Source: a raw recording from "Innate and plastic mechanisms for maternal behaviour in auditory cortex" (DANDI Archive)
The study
Mouse pups away from the nest emit ultrasonic distress calls, and virgin females can learn to retrieve them while co-housed with a mother and litter. The authors imaged calcium in excitatory or inhibitory auditory cortex neurons of females while playing tones, pup calls and tempo-morphed calls, to ask how much call sensitivity is innate and how experience and oxytocin shape it.

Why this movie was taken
It is one of many recordings. Virgin female NV39 (C57BL/6) was tested for retrieval every 12 hours and imaged at baseline, first retrieval and after retrieval onset; this is the first-retrieval stage. Two-photon imaging in vivo of a calcium indicator (type not recorded) in excitatory neurons; a cell brightens as calcium rises with firing. Prototypical (most common inter-syllable interval) and non-prototypical calls were played; the session name lists J1A, J8A and J3A (J8A prototypical). Sound times are not stored, so no change can be tied to a call. One grey panel, 232 frames over 59.14 s (about 3.9 per second), excerpted from raw frames 628-861 of 1220. Three-frame (0.8 s) running mean, slight smoothing, fixed contrast; no motion or bleaching correction. Scale not recorded; the picture may be rotated or mirrored.

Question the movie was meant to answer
Which excitatory cells, if any, change brightness while prototypical and non-prototypical calls are played, and how?

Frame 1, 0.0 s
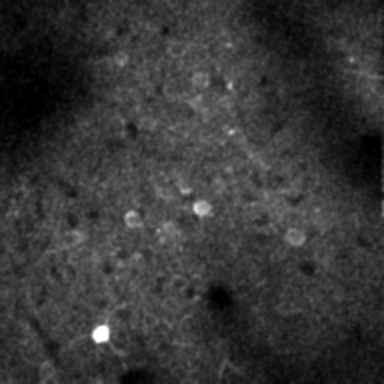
This is auditory cortex in a living virgin female mouse, at the stage when she first retrieves pups. Its excitatory neurons receive sound-driven input from the thalamus and from neighbouring cortical cells, while local inhibition, not visible here, keeps their firing sparse. Each spike opens voltage-gated calcium channels. The indicator reports that calcium within a fraction of a second and then fades over roughly a second as the cell pumps it out, so brief bursts should appear as flashes. The experiment asks which cells respond to pup calls at the usual tempo, at altered tempos, or at both.

At the start most neurons are dim, consistent with sparse firing. A few somata stand out as rings, because the indicator fills the cytoplasm and is largely kept out of the nucleus. Between them, the diffuse glow is neuropil, the mesh of dendrites and axons, and the broad dark areas are probably blood vessels or their shadows. One neuron is saturated right across its soma, with several dendrites visible. It could be firing strongly, but it may instead be overfilled with indicator or unhealthy, with indicator in its nucleus. One frame cannot separate resting brightness from activity; only changes over time can.

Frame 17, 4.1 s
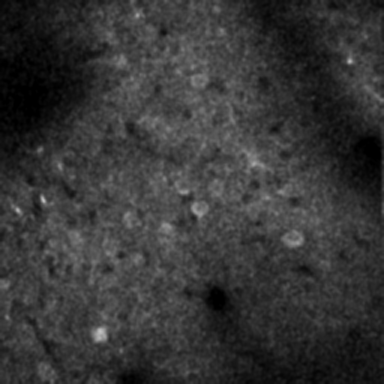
Different excitatory neurons are active at different moments, as expected of sparse cortical firing. The saturated neuron loses about half its brightness by 2.0 s, probably because it had just fired a burst and was clearing calcium, so the earlier suspicion of overfilling alone was too strong. It then rebounds by nearly half to a second, smaller peak at about 3.1 s before fading again, as a few more spikes would produce. Its centre still looks filled, however, so indicator in the nucleus remains possible.

The central ring-shaped neuron instead brightens until about 0.8–1.3 s and then declines. A small oval neuron between these two flares near 2.8 s, almost with the rebound, and is nearly gone by 4.1 s; the two may share an input. A branched process near the lower edge also brightens briefly at about 0.5–0.8 s. By 4.1 s, short bright segments light up near the left edge, probably dendrites or axons crossing the plane.

The right-hand ring-shaped neuron stays steady, and the small dark profiles around the cells keep their places, so neither a uniform brightness change nor a large focus drift explains these events. None of this can be assigned to a call.

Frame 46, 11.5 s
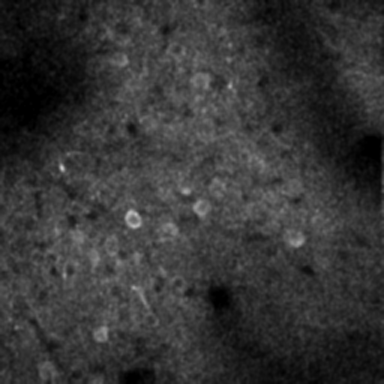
Several excitatory neurons become active almost together after a quiet spell. Between 11.0 and 11.5 s, a previously faint neuron left of centre flares into a sharp ring, probably from a burst of spikes. Its dark nucleus suggests healthy cytoplasmic labelling. A thin process below it lights up slightly earlier; it runs past a faint ring-shaped soma, but nothing shows that it belongs to that cell. A few fainter rings also emerge nearby.

The formerly saturated neuron sinks almost into the neuropil by about 7.7–9.0 s, then begins to return with a dimmer centre in step with the flare. This makes permanent overfilling or a nucleus full of indicator unlikely. Its earlier decline over several seconds probably reflects continued firing or a heavy calcium load.

The central neuron dims by 10.2 s and partly recovers, while the right-hand one stays bright. Shared synaptic input, from sound or spontaneous cortical activity, could recruit this subset; a small focus shift might add some faint rings but poorly explains the strong flare.

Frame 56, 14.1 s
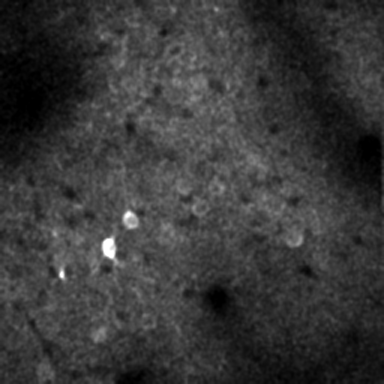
Activity passes between neighbouring excitatory neurons rather than recruiting them all at once. The neuron that flared at 11.5 s climbs to a peak near 12.0 s, then loses about a quarter of its brightness by 14.1 s, probably from further spikes or a large calcium load still being cleared. The formerly saturated lower neuron rises with it and holds a modest plateau until about 13.3 s. The faint ring just beside the flaring neuron brightens modestly by 12.8 s, then saturates between 13.6 and 14.1 s with short dendrite stubs visible, as expected if a few spikes gave way to a strong burst. The lag of about 2 s is far longer than a synaptic delay, so separate or sustained inputs fit better than one cell directly triggering the other.

Two aligned spots farther away brighten and fade together at about 11.8–13.3 s, possibly one active neurite crossing the plane twice. Around 12.8 s the thin process disappears, a branched one appears near the lower edge, and the central neuron dims. The small dark profiles and faint rings around them keep their cross-sections, so a large focus shift is unlikely; calcium rising in some neurites and falling in others is the likelier reading, although a slight wobble could still affect such thin structures.

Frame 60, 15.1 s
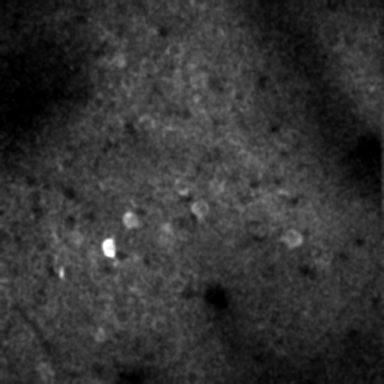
One excitatory neuron holds its calcium high while its neighbour clears. The soma that saturated at 14.1 s stays saturated until about 14.9 s and has barely begun to dim by 15.1 s, so it is probably still firing or carries a heavy calcium load. Its dendrite stubs fade first, as expected if thin branches, with more membrane for their volume, extrude calcium sooner. The neuron that flared at 11.5 s loses more than a quarter of its brightness over the same second while keeping its place, a pace that fits calcium extrusion after a burst. The bright neurite segment beyond the pair fades after 14.6 s.

The central neuron's ring strengthens, reaching about one and a half times its 14.1 s brightness by 14.9 s, and gains a short process below it. Modest firing is plausible there, since the right-hand neuron's overall brightness does not change.

The right-hand neuron's crescent fills out slightly and a few faint arcs appear among the upper cells, so the imaging plane may wobble a little. Most small dark profiles stay matched to their earlier appearance, however, so the plane remains close to its usual depth and these changes can mostly be read as calcium.

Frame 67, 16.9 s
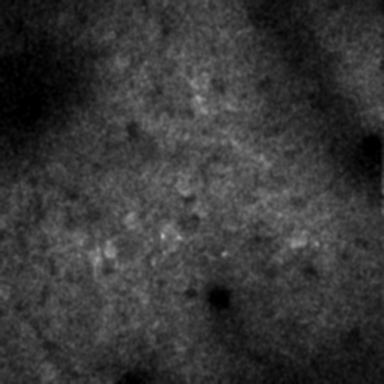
The neuron that saturated at 14.1 s is probably clearing its calcium. Its soma loses half its brightness in about 1.1 s after 15.1 s and ends only modestly brighter than the neuropil, a pace that fits a burst ending. Until about 16.4 s the surrounding small dark profiles hold their places, so the plane contributes little to this fade. The neuron that flared at 11.5 s also dims, more gently, and the central neuron's ring weakens after 15.4 s.

The imaging plane then steps abruptly between 16.6 and 16.9 s. The central neuron closes into a small, even disc as if the plane were reaching its cap, the cell just above it opens from an arc into a fuller ring, most rings blur and the thin vessel is lost. Brightness changes from this point on are therefore hard to read as firing.

Bright puncta appear together around the faint soma right of the fading pair and beside the right-hand neuron, and a faint third soma with a thin process emerges just beyond the pair. The puncta are probably neurites newly in the plane, though local calcium entry cannot be excluded, so they are weak evidence for activity.

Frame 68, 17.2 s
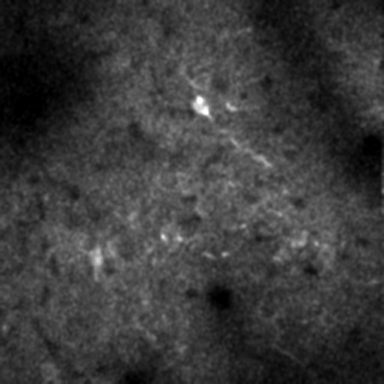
The imaging plane probably jumps to a new depth within about half a second, exposing other parts of the excitatory network. Several cell bodies sink into the neuropil together while sharp neurite segments appear across the field, yet the broad vessel shadows hold their places, so the movement is mainly in depth. A burst of firing would brighten particular cells without swapping so many cross-sections at once.

The most striking arrival is a compact, saturated neuron among the upper cells, its tapered end in line with a long, broken process that is probably its dendrite dipping in and out of the plane. Its brightness fits high calcium, but it may have been bright before the shift; whether it fades will help decide.

The fading pair nearly vanishes into the neuropil. A third soma lying just beyond it, on the side away from the puncta, brightens instead and shows a thin process. It is a separate cell, so its arrival says nothing about renewed firing in the pair; resectioning and new activity are both possible there. The puncta persist and sharpen, supporting the earlier reading that they are neurites.

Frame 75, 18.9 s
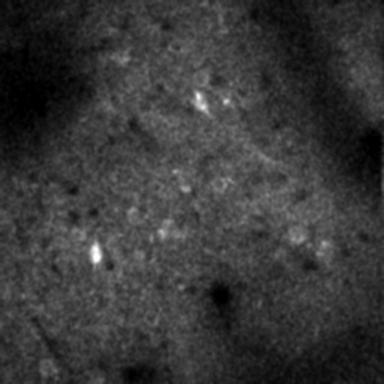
The imaging plane probably moves on from the neurite-rich depth without returning to its usual one, so the network again shows more cell bodies, though not the earlier set. The long dendrite and scattered neurite segments fade from 17.7 s, the puncta lose their sharpness by 18.7 s, and faint rounded somata stand out near the puncta and among the right-hand cells, while the central rings stay poorly matched to their earlier appearance.

The compact upper neuron saturates at 17.4–17.9 s, then dims to half by 18.9 s and narrows into an irregular sliver. Calcium clearance could contribute, but the shape change and loss of its aligned dendrite suggest the plane is leaving its soma, so the fade does not settle whether it had fired.

The third soma, just beyond the pair that faded earlier, is better evidence for activity. It saturates by 17.4 s, dips slightly near 18.4 s and rises again by 18.9 s as its process disappears. Continued firing or a second burst could sustain its calcium, although a brighter cross-section may explain the onset, which frame averaging would also make look gradual.

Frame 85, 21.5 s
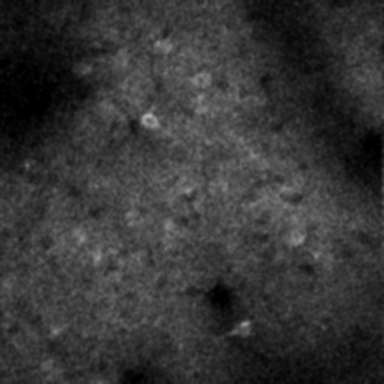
A fresh excitatory neuron becomes active as an earlier one clears its calcium. The third soma, beside the pair that faded earlier, keeps its oval outline while losing about half its brightness in the second after 19.0 s, then nearly merges with the neuropil by 21.5 s. Fading before its shape is lost suits calcium extrusion and buffering after firing, though later drift probably helps hide it.

The plane keeps drifting until about 20.7 s. The central cell rings dissolve and the compact upper neuron's remnant disappears, so those losses are poor evidence of silencing.

The clearest new event comes between 21.0 and 21.5 s, when an upper neuron beside a small dark vessel profile lights up as a sharp ring with a dark nucleus. Nearby cells and the vessel profile barely change, so a spike burst is more likely than refocusing. Another upper soma brightens faintly with it, perhaps through shared input. Near the large dark vessel profile, a soma with a tapered process has stayed bright since 20.7 s; because it emerged during the drift, firing is less certain there.

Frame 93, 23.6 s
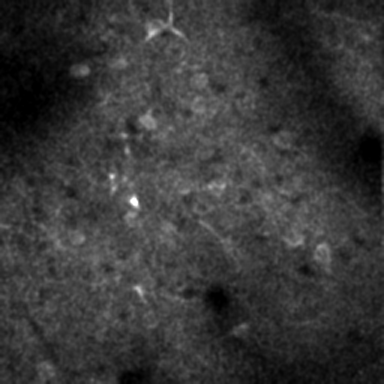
The upper neuron that flared beside the small vessel profile probably fires briefly and then clears its calcium. It peaks near 21.8 s and fades over about a second, a pace that fits calcium extrusion. Its dark nucleus also fills in, so the plane is probably sliding toward its cytoplasmic cap; that weakens the earlier case for firing without refocusing. The tapered soma by the large vessel profile loses brightness too, for either reason.

Between 22.8 and 23.3 s the plane probably jumps again, much as at 17.2 s. A forked process, a long curved neurite, a row of puncta and a right-hand ring appear almost together, while the upper neuron changes from a disc to an angular profile with a short process. Shared input could not by itself redraw so many cross-sections. The new saturated compact body near the puncta may be a small slice of a soma or a thick dendrite. Its brightness suggests high calcium or dense labelling, but its arrival with the shift makes the onset of firing unreadable.

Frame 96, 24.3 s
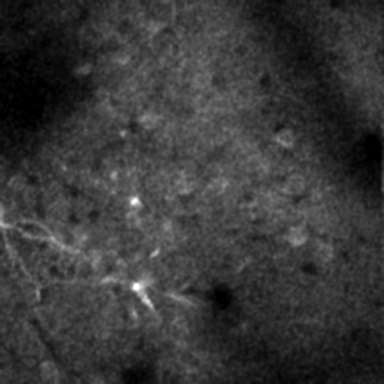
The imaging plane probably keeps moving into a dendrite-rich depth, so this interval shows more of the neurons' branching than of their firing. From 23.8 s, paired branches and a long side branch appear, converging on a bright spot at the left edge that may belong to a cell mostly outside the field. By 24.1 s the forked upper process has faded, the curved neurite is lost and the right-hand ring is dissolving. Spikes spreading back into dendrites could light up whole branches within a frame, but would not erase other cells' profiles together.

The short process left of the large dark vessel profile becomes a saturated spot with several radiating branches. It may be a thick dendrite cut at a branch point; the brightness allows high calcium or dense labelling.

The compact body near the puncta turns round, then shrinks and dims, while the faint soma beside it blurs. It is probably leaving the plane, though calcium clearance could contribute.

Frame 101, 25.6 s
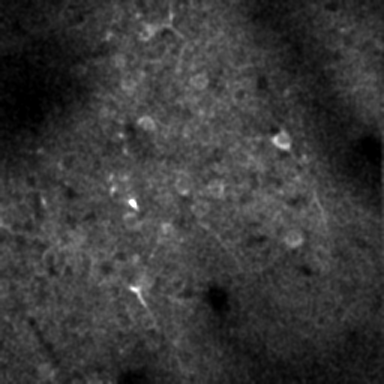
The imaging plane probably drifts back toward the depth seen near 23.3 s, so most changes again reflect which parts of the neurons are in view. The paired dendrites at the left edge fade by 25.1 s, and the saturated branch point thins into a small Y-shaped neurite, while the upper forked process returns from 24.8 s and faint rings sharpen across the tissue.

The compact body near the puncta shrinks until about 25.1 s, then re-expands into a saturated wedge as the puncta return. This recovery makes calcium clearance a poor explanation for its earlier dimming and supports a structure leaving and re-entering the plane.

The best candidate for firing is an angular neuron near the broad vessel shadow, beside its own small dark vessel profile. It is a different cell from the upper neuron that flared near 21.5 s, which stays a modest arc across the tissue. The angular neuron's cytoplasm emerges from about 24.3 s and brightens by more than half between 25.3 and 25.6 s, while the round right-hand neuron stays nearly steady. A few spikes could explain this, but neurites sharpen at the same moment, so refocusing remains possible.

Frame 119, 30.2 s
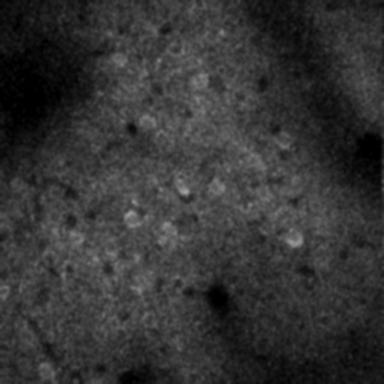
The angular neuron probably finishes its burst, after which the excitatory neurons seem mostly quiet and the imaging plane drifts back to a depth richer in cell bodies. The angular soma peaks near 26.1 s with a thin process in view, loses about half its brightness within a second, and is a faint ring in the same place by about 28.4 s, while the round right-hand neuron stays visible. That suits calcium clearance at the end of a burst, although its changing outline means refocusing contributes. No other soma gives a strong, isolated flare.

The upper forked process is gone by about 27 s. The compact body shrinks to a spot by 28.7 s, then almost vanishes as the faint soma beside it resolves into a ring. The branch point thickens at 26.4 s with a hazy body beside it, probably its soma just out of focus, dims, partly rebrightens at 28.7 s and is lost by 30.2 s. Renewed calcium entry could explain that rebrightening, but so could the plane wobbling.

Several central rings sharpen together by 30.2 s, which favours better-centred slices over coordinated firing.

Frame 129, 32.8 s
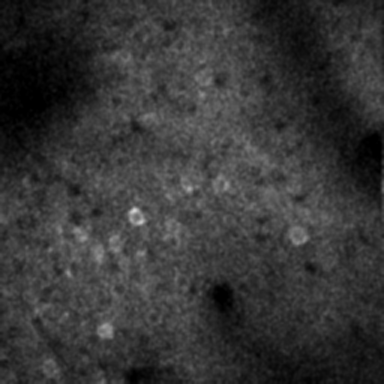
Several excitatory neurons left of centre probably become active together after the quiet spell. The clearest is the soma that had blurred into the neuropil by 31.0–31.5 s: it returns as a faint ring at 32.3 s and by 32.8 s is a bright, closed ring around a dark nucleus. A second soma nearer the lower edge first shows at 32.0 s and brightens more gradually, while a few small somata between them rise modestly. The round right-hand neuron dims slightly by 32.8 s, so excitation across the field did not rise uniformly. Shared synaptic input, sound-driven or spontaneous, could recruit such a local group.

The plane is still moving, however. The right-hand neuron changes from a crescent to a full disc by 32.0 s, a thin upper neurite comes and goes, and at the end the tissue shifts sideways. Refocusing could therefore explain the weak somata, and perhaps the lower one, whose filled profile could be a cytoplasmic cap. The bright ring now exceeds its well-focused 30.2 s appearance, making a spike burst likelier there.

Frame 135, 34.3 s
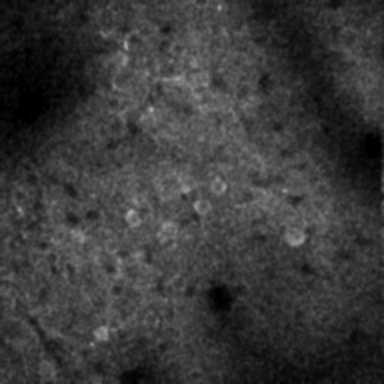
Two excitatory neurons probably finish a shared bout of firing and begin clearing calcium. The ring left of centre stays bright until about 33.3 s, while the soma nearer the lower edge keeps brightening until 33.3–33.5 s. Both then lose about half their brightness over the next second with their outlines largely preserved, at a pace that fits calcium extrusion. The lower soma's rise and fall make firing likelier there than the previous note allowed, and the small somata between them fade sooner, by about 33.5 s. The right-hand neuron stays steady, so the dimming is not uniform.

The central neuron that was bright in the first seconds reappears in its old place from 33.5 s, with the same thin process below it, peaks near 34.0 s and is already fading by 34.3 s. A few spikes could explain so brief a return, but dark nuclei with faint rims and the thin vessel sharpen elsewhere at the same time, so it may simply have come back into the plane. By 34.3 s the plane is moving again and short neurites appear among the upper cells.

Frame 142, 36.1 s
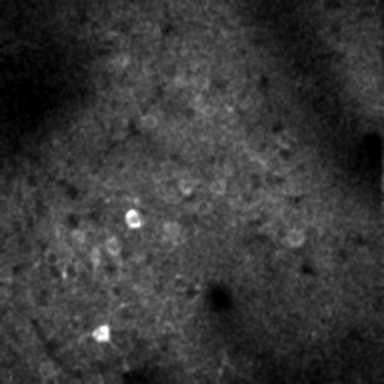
The two excitatory neurons that fired together near 33.3 s very probably burst together again, more strongly. The ring left of centre and the soma nearer the lower edge dim further until about 34.8–35.3 s, then brighten in parallel from 35.6 s and saturate by 36.1 s. Both keep their positions, the upper one keeps its dark nucleus, and the lower one now shows fine dendrites, as expected if high calcium extends into its branches. A second joint rise within about 3 s favours recurring shared input, from sound or ongoing cortical activity, though direct coupling cannot be excluded. The right-hand neuron dims slightly meanwhile, so the rise is selective.

The plane shifts first, mainly near 34.8 s, and has largely returned by 35.6 s. The upper neurites fade and the central ring with its process is lost, so sectioning and calcium clearance cannot be separated there. The compact body seen near 23–28 s, just beside the upper neuron, flashes back at about 35.1–35.8 s and fades as that neuron saturates, again as if briefly crossing the plane. Two small somata between the bursting pair emerge from 35.3–35.6 s, one of them the neighbour that saturated at 14.1 s. They stay modest, so weak firing and refocusing remain equally plausible.

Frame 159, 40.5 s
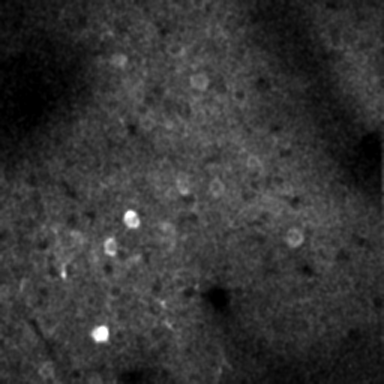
The two bursting excitatory neurons probably keep firing, holding their calcium high for more than 4 s, whereas their earlier, weaker bout faded to half within about a second. Both peak near 36.9 s. The lower soma then stays saturated, which hides any smaller bursts. The upper soma dims slightly by 38.9 s, partly recovers at 39.7 s and shows a patchy centre again by 40.5 s. A heavy calcium load clearing slowly could contribute, but renewed or sustained input better explains such a long plateau.

The plane stays unusually steady here, so smaller changes are better evidence than before. The lower neuron's dendrites stand out at 36.9 s and are largely gone by 37.6 s although its soma stays saturated; thin branches may clear calcium sooner, or firing may have slowed. The forked process near the lower edge brightens near 36.6 and again at 39.7 s, and a neurite left of the pair does much the same, so calcium entry into active neurites is plausible.

The neighbour that saturated at 14.1 s more than doubles into a clear ring between 38.4 and 40.2 s, while the small soma beyond it fades. The right-hand neuron's brightness is unchanged, so this neighbour has probably begun firing too.

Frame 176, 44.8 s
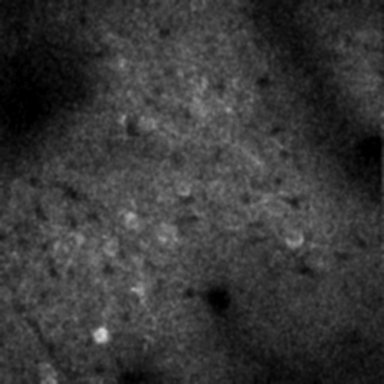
The bursting pair uncouples: the upper neuron mostly clears its calcium while the lower one probably fires again with a different partner. The upper soma fades gradually from 40.5 s and keeps its outline until about 44 s. The lower neuron dims by 41.2–41.5 s, resaturates by 42.0–42.5 s, then declines. The neighbour that saturated at 14.1 s, lying between them, follows the same dip and rise, shining as a bright ring by 42.0 s and peaking at 42.2 s. Recurring input may therefore recruit overlapping but changing groups.

A branched dendrite left of the large vessel profile, possibly the branch point seen at 24.3 s, also appears by 42.0 s. Neurites elsewhere emerge with it, so a slight plane movement may help. Yet most cell profiles keep their cross-sections, and the dendrite brightens further by 42.5 s as upper neurites fade, with a hazy body, probably its out-of-focus soma, beside it. Calcium entry probably explains much of this, followed by clearance over about 2 s.

From 44.3 to 44.8 s the lower neuron brightens slightly again, perhaps from a few more spikes. The right-hand ring has become a crescent by then, so refocusing contributes to the final changes.

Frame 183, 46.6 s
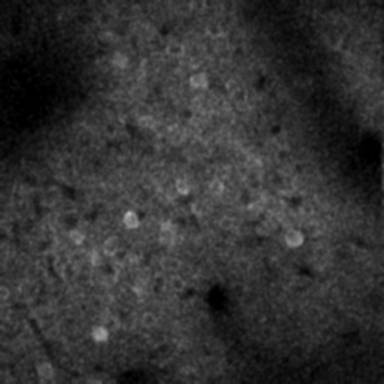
The bursting pair now diverges in the opposite direction: the lower neuron probably clears its calcium while the upper one may start firing again. The lower soma fades steadily from 45.1 s but keeps its outline and place. Even at 46.6 s it stands well above the neuropil, as expected when a heavy calcium load is pumped out without much new firing. The upper soma brightens from 45.1 s, before most other cells sharpen, and levels off as a compact, bright ring by 46.1 s. That modest rise could reflect a few spikes.

Refocusing is a serious alternative, because the plane probably drifts back to a cell-body depth between 45.6 and 46.1 s. The right-hand crescent fills into a disc, faint somata appear among the upper cells, and the thin vessel sharpens. The branched dendrite left of the large vessel profile shows a long side branch at 45.1 s, then nearly vanishes by 46.6 s; calcium clearance and loss of focus cannot be separated there.

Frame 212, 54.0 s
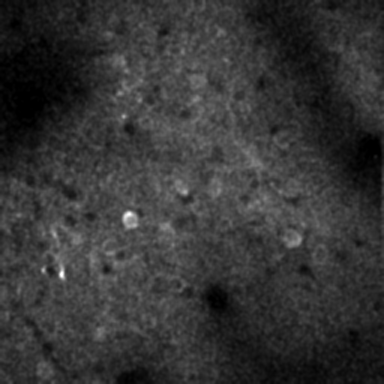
The pair's upper neuron fires what is probably its strongest burst since the two fired together, and this time the lower neuron follows rather than joining it. The upper soma dims by 47.9 s, rises steeply from 48.4 s and is saturated right across by 49.2 s, its dark nucleus hidden. The lower soma is still faint at that moment and brightens only from 49.7 s, peaking near 50.4 s. This lag of about 1.3 s suggests that shared input recruits them at different times, or that each has its own drive; it is too long for a single synaptic delay.

The lower soma nearly merges with the neuropil by 54.0 s. The upper one takes nearly 4 s to lose half its brightness and rises slightly again near 52.5 s, so a few further spikes probably add to a heavy calcium load. Its ring shows again by 54.0 s.

A neurite to the left of the pair shows as a bright spot with a thin process at 49.2 s, vanishes by 51.5 s and returns by 52.7 s. It rises and falls with the upper neuron, including the small rise at 52.5 s, while the plane stays steady. Repeated calcium entry is therefore likely, in a branch of that neuron or of one sharing its input.

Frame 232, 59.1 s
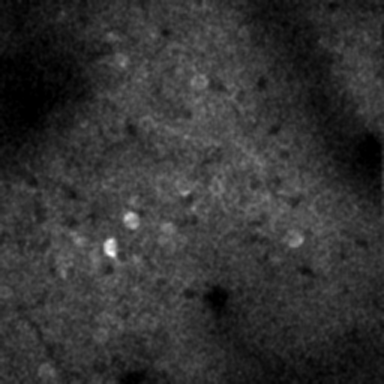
The upper neuron of the earlier pair bursts again, and its partner this time is the soma right beside it, the neighbour that saturated at 14.1 s and brightened with the lower neuron at 42.2 s. The upper soma dims until about 56.0 s, as expected of calcium clearance, while its neighbour is only a faint ring at 55.8 s. The neighbour rises first, from about 56.1 s, and is saturated by 56.6 s; the upper soma follows within about 0.3 s and both are strongest near 57.3 s. The soma nearer the lower edge stays faint and the right-hand neuron stays fairly steady, so excitation is local, again suggesting shared input to changing subsets.

The left neurite's bright spot fades by 56.0 s, returns with the burst and is nearly gone by 59.1 s. It has now followed the upper neuron through repeated bursts, so it probably carries calcium signals from the same cell or a shared input.

Both somata are clearing calcium by 59.1 s. The upper one has lost half its peak, while the neighbour stayed saturated for about 2 s and begins to dim only after 58.4 s, so it probably fired longer or took on more calcium. The tissue around them stays well matched, so drift adds little to the dimming. Without sound times, neither burst can be called a call response.

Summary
Excitatory neurons in auditory cortex fire sparsely. Spikes admit calcium, the indicator brightens, and the cell dims as calcium is cleared. A few neurons produced most of the convincing activity. The lower neuron, saturated at 0 s, faded over several seconds with a rebound at 3.1 s, and a central neuron was bright for the first seconds. An upper neuron flared near 11.5–12.0 s, with a weaker rise in the lower one, and its immediate neighbour saturated by 14.1 s and cleared by 16.4 s, while the plane was steady.

From about 16.7 to 27 s, depth shifts swapped cell bodies for dendrites, most abruptly at 16.6–17.2 and 22.8–24.1 s, so most brightness changes there are hard to read. A third soma beside the pair, bright at 17.4–19 s, and an upper ring at 21.5–22 s are possible exceptions. Smaller excursions followed near 28.4, 33 and 34.8 s. The upper and lower neurons brightened together near 33.3 s and again, more strongly, at 36.1 s, staying bright past 40 s. At 42.2 s the lower neuron rebrightened with the neighbour instead. The lower neuron followed the upper one by about 1.3 s at 49–50 s, and at 56.3–57.3 s the upper neuron and neighbour fired together. Recurring shared input to changing subsets probably explains this, with local inhibition a possible, unseen influence.

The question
The movie answers the question partly. It shows which cells brighten, but not whether calls drove them. The strongest candidates are the upper neuron, its neighbour and the lower neuron. Each goes from near the neuropil to saturation, then fades over one to several seconds. The best evidence is at 11.5–16.4, 36–43, 48.5–54 and 56–59 s, when positions and surrounding tissue hold and the right-hand neuron stays steady. The 33.3 s bout is weaker evidence because the plane was moving. Frames such as 17.2 and 24.3 s show resectioning instead. Two other recordings from this mouse show the upper and lower cells active again, one with prototypical calls and one with tempo-morphed calls, so activity in this recording alone does not make them selective for either. With no sound times, responses to prototypical and non-prototypical calls cannot be compared, and one session cannot show an effect of retrieval experience.

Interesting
1. The cells change partners: upper with lower at 33.3 and 36.1 s, lower with neighbour at 42.2 s, upper with neighbour at 56.6 s. A neurite to their left tracks the upper cell. Overlapping assemblies could receive different inputs; in other work, repeats of one sound activate differing auditory cortex ensembles (PMC12685297). I am fairly confident in the pairings but not in their cause. Repeated trials with logged sounds, silent blocks and correlation analysis would separate sound-driven from spontaneous recruitment.

2. The lower neuron's calcium stays high for over 4 s after 36.1 s, but after the bout at 33.3 s, which was about half as bright, it falls to half in little more than a second. Prolonged firing, a heavier calcium load or saturation of the indicator or display could explain this. I am fairly sure of the difference, less of the cause. Cell-attached recording during imaging, or faster unsaturated imaging, would distinguish them.

3. The plane's jumps at 16.6–17.2 and 22.8–24.1 s may reflect body movement. In other work, behaving mice show axial shifts of several microns (PMC7318612), and locomotion raises ongoing activity in many auditory cortex neurons while weakening sound responses on average (PMC10499203), so motion could be both an artefact and a biological variable. The depth shift is likely; its link to behaviour is a guess. Synchronised body video, pupil tracking, volumetric imaging and a calcium-insensitive second marker would test it.

